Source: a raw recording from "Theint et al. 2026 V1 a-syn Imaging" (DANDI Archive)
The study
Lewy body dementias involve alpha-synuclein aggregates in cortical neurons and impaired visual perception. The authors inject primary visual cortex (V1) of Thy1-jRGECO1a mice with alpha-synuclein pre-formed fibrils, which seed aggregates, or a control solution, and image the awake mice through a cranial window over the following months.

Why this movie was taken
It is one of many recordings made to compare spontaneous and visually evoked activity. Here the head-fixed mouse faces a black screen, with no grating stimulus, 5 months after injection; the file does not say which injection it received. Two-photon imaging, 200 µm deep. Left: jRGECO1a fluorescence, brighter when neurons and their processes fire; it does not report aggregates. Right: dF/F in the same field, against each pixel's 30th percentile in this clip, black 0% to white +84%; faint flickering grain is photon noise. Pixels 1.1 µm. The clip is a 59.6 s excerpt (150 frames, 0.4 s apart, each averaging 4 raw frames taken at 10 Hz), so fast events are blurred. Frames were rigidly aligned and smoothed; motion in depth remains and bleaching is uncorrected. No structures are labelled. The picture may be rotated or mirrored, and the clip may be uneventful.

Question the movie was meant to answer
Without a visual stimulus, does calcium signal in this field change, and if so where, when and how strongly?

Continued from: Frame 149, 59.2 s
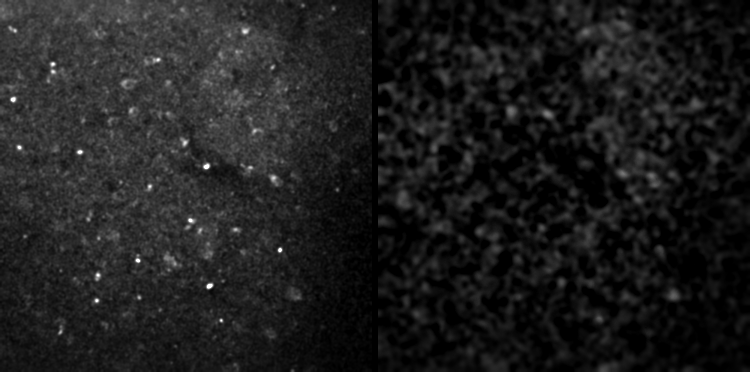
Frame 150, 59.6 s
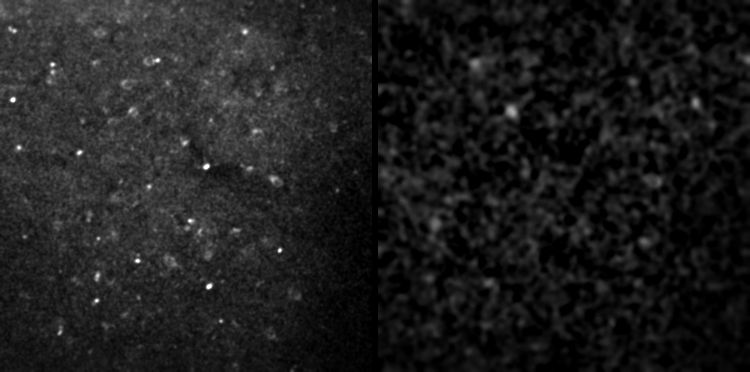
The circuit stays mostly quiet, with one upper-field soma to the left of the vessel giving the clearest signal. It was modestly elevated at 59.2 s and is brighter in both signals at 59.6 s, while a neighbour that had been similarly elevated returns to baseline. Such opposite changes in nearby cells make new or continued spiking plausible, and this is the same neuron that was intense at 28.8 and 44.8 s. A weaker soma farther up, and another across the upper field, rise in this frame only, too briefly to call firing.

The patch of stronger neuropil in the upper field has evened out to a low level across the field, so any extra input there has ended. The deposits and the fixed texture of the tissue are unchanged, so these differences do not come from a shift of the focal plane. The clip ends, as it began, with sparse, asynchronous somatic signals.

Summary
Layer 2/3 neurons in V1, probably mostly pyramidal cells, fire sparsely, held down by inhibition. Spikes admit calcium, jRGECO1a brightens, and the signal fades quickly as calcium is cleared: in other work its half-decay in these lines is 0.11–0.18 s (PMC6181368). Longer signals therefore probably mean continued firing. Without a grating, ongoing recurrent, thalamic and arousal-related input probably drives this activity.

Separate cells rise in turn. A low soma fires at 0.0, 5.6 and 45.2 s; a low ring-like soma at 10.4–11.2 and 51.2–52.0 s; an upper-field soma at 28.4–29.6, 44.8–45.2 and 49.6 s; a cell near the lower edge from 30.8 and at 38.8 s; a left-side cell repeatedly from 38.0 to 42.4 s. The ring-like cell near the upper edge fires at 8.0, 21.6, 43.2, 45.6, 49.6–50.0 and 55.6 s. Neuropil rises by about 11–12% at 9.6, 13.6 and 21.6 s and 9% at 58.4 s, and falls 13% below baseline in a field-wide silence at 35.2 s. The tissue moves at 12.8–14.0 and 51.2 s.

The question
Answered for this clip. Calcium signal does change without a stimulus, mainly in scattered single somata throughout the field. A cell's largest event typically lasts 0.4–0.8 s at half height, and up to about 2 s. The strongest exceed the +84% display limit, peaking at about 130–150% in raw fluorescence. Rises above 30% vastly outnumber equal dips, so most are not noise. Neuropil changes are weaker and either field-wide or in local patches. Outside 8–15 s and 51–52 s the deposits and tissue texture stay constant, so movement in depth does not explain them; within those periods it remains a confound. The deposits do not follow the neuropil, which excludes changing illumination. Bleaching is slight, at most about 2%. I saw no population-wide burst of somata. One clip, with the injection unknown, cannot show any effect of alpha-synuclein or compare spontaneous with evoked activity.

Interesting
1. Some neurons return while many stay quiet: the ring-like cell near the upper edge fires at least six times in a minute. A more excitable or strongly connected subset could explain this. Fairly sure of recurrence, unsure of cause. Test: longer recordings and event rates per cell across sessions.

2. Shared input seems to pause and restart. The whole field darkens at 35.2 s while the deposits stay bright, and neuropil recovers from one side before overshooting at 36.8 s. A patch below the vessel lights up at 26.0, 28.0 and 56.8 s, and single somata can fire as neuropil dims (50.0 and 56.0 s). In other work, V1 neuropil fluctuations are coherent over at least 200 µm (PMC5519560). Fairly sure of the pattern, unsure of its source. Test: local field potential, pupil and locomotion recorded together with imaging.

3. The low ring-like soma is strongly active only around the two episodes of brain movement. It could be driven by the animal's movement or exposed by the shifted plane. Excitatory V1 cells were largely unresponsive to locomotion in darkness in other work (PMC5030095). Unsure. Test: imaging several planes at once with a calcium-insensitive fluorophore and a treadmill signal. The steady bright deposits could serve as a partial reference; lysosomal jRGECO1a is known in these mice (PMC6181368), though lipofuscin is not excluded.

